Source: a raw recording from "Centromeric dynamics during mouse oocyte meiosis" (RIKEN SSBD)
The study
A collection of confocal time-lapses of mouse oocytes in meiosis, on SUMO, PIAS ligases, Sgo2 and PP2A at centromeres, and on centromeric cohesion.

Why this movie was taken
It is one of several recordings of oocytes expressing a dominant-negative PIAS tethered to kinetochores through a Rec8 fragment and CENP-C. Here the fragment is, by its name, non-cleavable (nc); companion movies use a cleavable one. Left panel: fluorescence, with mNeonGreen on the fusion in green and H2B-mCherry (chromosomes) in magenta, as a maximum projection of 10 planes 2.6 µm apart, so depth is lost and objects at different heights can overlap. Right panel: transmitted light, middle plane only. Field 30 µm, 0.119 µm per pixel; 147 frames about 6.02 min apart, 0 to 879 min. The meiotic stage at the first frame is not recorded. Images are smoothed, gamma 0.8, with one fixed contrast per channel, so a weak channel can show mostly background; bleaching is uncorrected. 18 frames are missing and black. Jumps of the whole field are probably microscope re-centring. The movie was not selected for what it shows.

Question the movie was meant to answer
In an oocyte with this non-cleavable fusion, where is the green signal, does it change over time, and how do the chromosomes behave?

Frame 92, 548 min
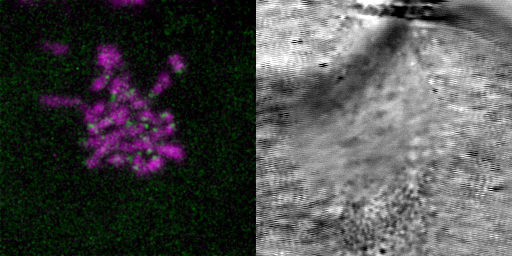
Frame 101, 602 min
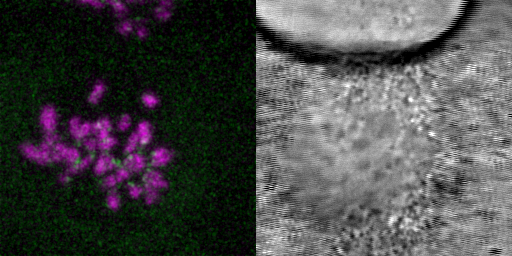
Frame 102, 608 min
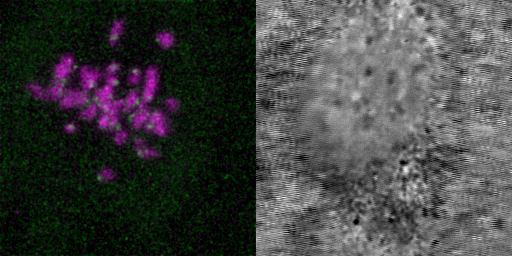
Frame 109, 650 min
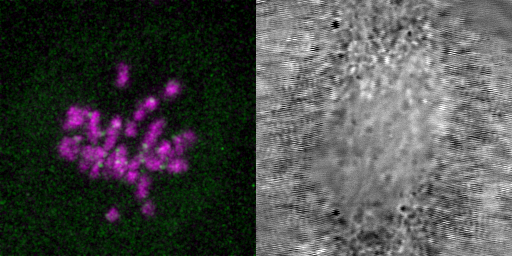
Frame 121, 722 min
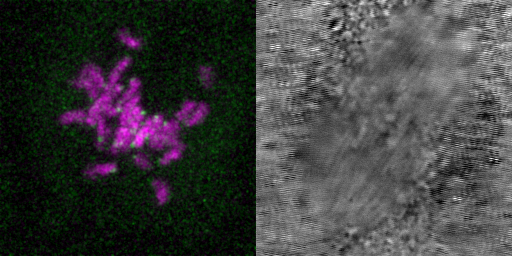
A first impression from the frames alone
Stray bodies in meiosis II look like single chromatids, although the PIAS fusion stays at centromeres. Seen: slim rods of about 3-4 µm, most with at most one visible fusion focus, repeatedly leave and rejoin the set. Earlier measurements gave isolated strays mostly 1-3.5% of the set's H2B-mCherry, against about 5% expected of one sister pair in 20 and about 2.5% of one chromatid; isolated bodies in a cleavable-fusion companion held 4-5%. Known: Sgo2-PP2A must keep centromeric Rec8 intact for sisters to stay paired after anaphase I. Inference: holding a dominant-negative PIAS at centromeres through anaphase I may weaken that protection. One oocyte and 2.6 µm plane spacing leave this open.

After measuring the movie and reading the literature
Tethered SUMO-ligase blocker: sister chromatids appear split
In one mouse egg cell, where a disabled SUMO-attaching enzyme stays fixed to the centromeres, most loose chromosomes in the second division are about half the expected size, as if paired sister chromatids had come apart too early; this is probably the effect the experiment was built to show.

What could not be tested comes first. There are no raw stacks, spreads, Rec8 or Sgo2 stains, and no non-cleavable fusion with active PIAS, so the cause of what follows is not established by these movies.

After meiosis I a mouse oocyte should keep twenty chromosomes, each a pair of sisters joined at the centromere. The reader proposed that rods wandering from the meiosis II set in this oocyte are single sisters. The rods are plainly there from frame 92 to about 132. I measured the H2B of each isolated, in-focus body as a share of the set in that frame. In this one oocyte 99 of 115 readings fall below 4%, median 3.2%, and the median stays at 2.9-3.3% in four successive time blocks. Meiosis I bivalents, which should read 5%, read 6.0% with the same method. In the one usable cleavable oocyte, L28, 5 of 57 readings are below 4%, median 5.3%. The rods are thinner, and more bodies are counted: median 23-28 against 19-22 in meiosis I and 17-19 in L28.

Could the projection have made this? It can produce single low readings: 27 of 138 bivalents in L28 also fall below 4%, though only 8 of 178 in this oocyte, and plane spacing can dim a body. It does not readily explain a shift of the whole population together with a higher body count.

Several results limit the claim. Foci per body do not separate the groups. L27, also non-cleavable, is mixed: 22 of 38 readings are below 4% once polar-body frames are dropped, but its body count is not raised. L11 gives pair-sized bodies from a set of uncertain identity. Two cleavable movies gave no meiosis II data. The comparison is thus one clear and one mixed oocyte against one.

The likely cause is that PIAS(dn), held where separase cannot release it, blocks the centromeric SUMO pathway after anaphase I. That rests mainly on print. PMC12436617, the nearest paper opened, states that SUMO and PIAS are required for pericentromeric cohesin maintenance after anaphase I, citing Ding et al. 2018, by title, constructs and figure label the probable source, which I could not open. The same text offers SUMO as an alternative to undetectably low Sgo2, so the reader's Sgo2-PP2A route is untested and not favoured. Single sisters are also known after Mps1 inhibition and centromeric Rec8 cleavage.

The observation holds in this oocyte; as biology it is what the experiment was apparently designed to show. Little is left as new.

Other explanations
1. Whole pairs under-read by projection and 2.6 µm plane spacing (0.07). A simulated axial FWHM of 2 µm loses over 40% of signal in a third of positions, and bivalents do show a low tail (up to 27/138). Against: same-stack bivalents in this oocyte are low in only 8/178, L28 pairs in 5/57, and the body count rises.
2. Polar-body or debris fragments (0.03). Present in frames 92-101; result unchanged without them.
3. Small chromosomes stray preferentially (0.03). Mouse chromosomes differ about three-fold in size (established knowledge), but L28 shows no such shift.
4. For the cause: the persistent Rec8f-CENP-C tether itself, expression level, light damage or background separation (together about 0.3). Young mouse oocytes show PSCS in about 8% (PMC5454377), so one or two oocytes are not decisive.
5. Sisters already separate at anaphase I. Not excluded; the set is compact in frames 73-84.

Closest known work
Nearest opened: PMC12436617 (passages): states, citing Ding 2018, that SUMO and PIAS maintain pericentromeric cohesin after anaphase I; same claim. Its own experiments concern separase inhibition and also give single sisters. Left as new here: only a live-mass measurement in one oocyte.
Ding 2018 Curr Biol (not in PMC, not opened): apparent source.
PMC5612927 (opened, passages): Mps1 inhibition displaces Sgo2; single sisters in 82% of mouse oocytes. Same outcome, different pathway, some already at anaphase I.
PMC8629431 (opened, passages): centromeric Rec8 cleavage gives single chromatids after meiosis I in live H2B-mCherry movies. Same appearance, different cause.
PMC7617652 (opened, passages): human oocytes lacking an SGO2 bridge have more single chromatids.
PMC5454377 (opened, passages): PSCS 63% in old, 8% in young mouse eggs.
PMC8013787 (opened, passages): deprotection at meiosis II; no SUMO in returned passages.
PMC8206635 (opened, passages): review; this effect not in returned passages.

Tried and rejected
Foci per body: came out against, does not discriminate. Body count in L27: came out against, not raised. L11: dim set of uncertain identity, pair-sized bodies. 160623_L39 as a meiosis II control: still in meiosis I at frame 145. 160701_L39: leaves the field. Absolute set intensity between stages: unusable, totals do not halve after division. Timing of sister separation: unresolved in frames 73-84.

